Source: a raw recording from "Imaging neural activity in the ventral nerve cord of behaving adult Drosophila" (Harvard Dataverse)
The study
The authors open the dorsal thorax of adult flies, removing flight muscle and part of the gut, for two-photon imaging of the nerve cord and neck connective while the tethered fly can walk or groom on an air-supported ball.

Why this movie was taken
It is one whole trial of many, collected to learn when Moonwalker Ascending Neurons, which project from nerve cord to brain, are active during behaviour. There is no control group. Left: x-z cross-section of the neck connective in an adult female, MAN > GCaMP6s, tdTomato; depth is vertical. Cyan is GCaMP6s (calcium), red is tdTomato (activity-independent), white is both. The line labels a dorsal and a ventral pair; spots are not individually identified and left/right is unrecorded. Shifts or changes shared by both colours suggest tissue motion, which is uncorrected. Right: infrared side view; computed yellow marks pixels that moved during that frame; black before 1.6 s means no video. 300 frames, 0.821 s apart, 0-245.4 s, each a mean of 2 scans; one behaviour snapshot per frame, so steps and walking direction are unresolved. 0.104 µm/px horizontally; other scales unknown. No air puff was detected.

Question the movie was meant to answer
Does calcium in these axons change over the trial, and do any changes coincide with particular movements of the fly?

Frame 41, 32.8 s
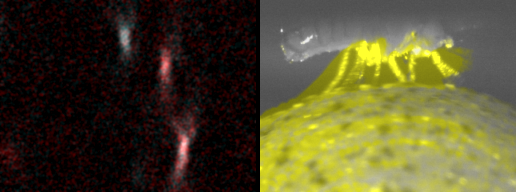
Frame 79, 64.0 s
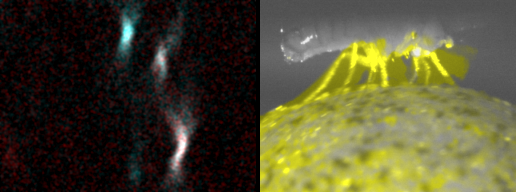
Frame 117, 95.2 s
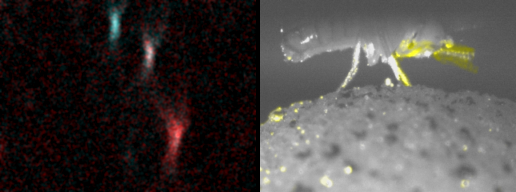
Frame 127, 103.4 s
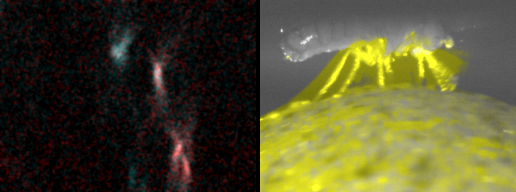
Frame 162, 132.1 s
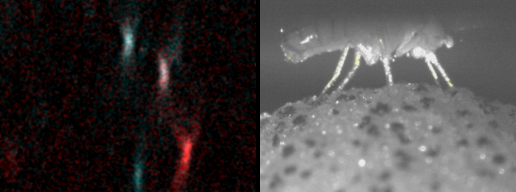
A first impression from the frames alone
Dorsal axons stay silent for about 2.5-4 s of leg movement, then switch on abruptly. Seen: at well-timed onsets the legs move while the dorsal ratio stays low, then it jumps within one or two frames (legs 12.3 s, calcium 15.6 s; 137.9 and 141.2 s; 167.4 and 169.9 s; 223.2 and 225.7 s). Established: GCaMP6s slowness rounds off a prompt response and would not hold it flat for seconds before a step. Inference: the neurons may report a later action in the bout, or integrate effort to a threshold, telling the brain that effort persists rather than that movement has begun.

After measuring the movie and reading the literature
Dorsal axons fire at a later jerky action
In a tethered fly, two nerve fibres running from the body to the brain often stay quiet while the legs start walking and switch on a few seconds later, probably because they report a later whole-body action such as the push against the ball that the authors described, although the push itself cannot be seen at this frame rate.

Two limits first. The push that I infer cannot be seen at one behaviour snapshot per 0.82 s, and the movement measure that supports it fails in fly 4.

Moonwalker ascending neurons carry signals from the nerve cord to the brain. The first reader saw the putative dorsal pair stay dark after the legs began to move, then switch on. That is there at 4 of 4 cited onsets, with lags of 2.5-3.3 s, although only two are flat before the step. In the whole movie 12 of 14 bouts have their first dorsal jump 1.6-4.2 s after onset. The red, activity-independent signal does not step, and the rise outlasts the tissue motion at 21 of 22 jumps, so motion does not make it. Averaging two scans hides any timing finer than about 1.6 s.

The regular wait belongs to this trial and not to the cell type: 6 of 16 bouts in a second trial of the same fly, 0 of 12 in fly 1 and 0 of 10 in fly 4. Fly 1 walks for 18 s with the dorsal signal at its floor.

What marks the jump in fly 2 is a different movement. Abdomen motion is high at 18 of 22 jumps in main and 17 of 17 in the second trial, against a quarter of equally mobile frames. The first jump has more abdomen motion than the wait before it in 10 of 12 and 10 of 10 bouts. Ball motion does not separate jumps from waits. Abdomen motion with a calcium-like decay explains the dorsal signal better than leg motion, R2 0.69 against 0.56 and 0.57 against 0.25. By eye the ball moves fast during the wait and slows or jerks at the jump. In fly 1 only lateral tissue shift is clearly raised (8 of 11); in fly 4 neither measure is (8 of 16 for either, near chance).

Counting effort is less likely but not excluded in fly 2. In main, time since onset predicts the first jump slightly better than abdomen motion does, and one of two cross-trial tests favours time. The second trial and the other flies do not.

The source paper names a likely action: dorsal events occur when the fly extends all six legs and pushes down on the ball. A later paper from the same laboratory finds these neurons encode pushing and backward walking, and forward walking more weakly. Quiet early walking followed by a step at the first push fits both. So "a later action in the bout" is supported for fly 2 and largely published; "integrated effort" is not supported. Left over is the interval from bout onset. Full-rate video with ball rotation would decide: take out each bout's push times and ask whether elapsed walking still predicts firing.

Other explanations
1) Integration of effort or time to a threshold, about 10%. For: in main, time since onset predicts the first jump (AUC 0.82) better than abdomen (0.73) or tissue (0.74); CV of summed leg movement 0.22; 1 jump in 41 at-risk frames before 1.7 s, then 7 of 13. Trained on 1827 and tested on main, time+summed leg (0.81) beats abdomen+tissue (0.75). Against: the reverse transfer gives 0.70 vs 0.89; CV of summed leg movement elsewhere is 0.48, 0.58, 0.66; fly 1 walks 18.1 s with the ratio at most 0.32 (98th percentile 1.57), and 4 jump-free runs there last 10-18 s; within fly 2, 1827 has a 9.8 s jump-free run. 2) Dorsal activity goes with slowing or arrest of walking rather than a push, about 8%: not separable here. 3) GCaMP6s slowness on a prompt response, about 3%: two onsets are flat then step, but leg movement still explains R2 0.56 in main. 4) Motion/focus artefact, about 2%. 5) Sync error, about 2%.

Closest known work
PMC6197219 (opened in parts): same dataset and neurons; dMAN events mark pushing. Differs: aligned to calcium events, no wait from bout onset. PMC10076225 (opened, passages): MANs show prominent encoding of pushing and backward walking and weaker encoding of forward walking, "very frequently generated" and often co-occurring with pushing; this fits quiet early walking. It also reports other ascending neurons (PE-ANs) that integrate proboscis extensions over more than 10 s, as a ramp: different cells and shape. PMC11446846 (opened, passages): brake neurons ramp before grooming halts; different cells. Left as new: only the interval from bout onset in one fly, and the earlier ventral rise at some onsets.

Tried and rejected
Ball sharpness as a speed proxy did not track dorsal rises (correlations at most 0.15), so ball slowing is judged by eye only. Vertical tissue shift likewise. "Ventral before dorsal" is not a rule: earlier in 4 of 14 (main) and 7 of 16 (1827), later in 2 and 3. Corrected from my first version: the fly 4 jump at 145.4 s did not follow 20 s of silence, since smaller threshold crossings occur at 125.8 and 133.0 s, leaving about 10 s; and its 18.2 s run starts at the movie's beginning with the ratio still decaying, so it is not used. Fly 4 has two frames with meaningless denominators, so ratios were clipped. Searches found no paper on a delay in MANs.

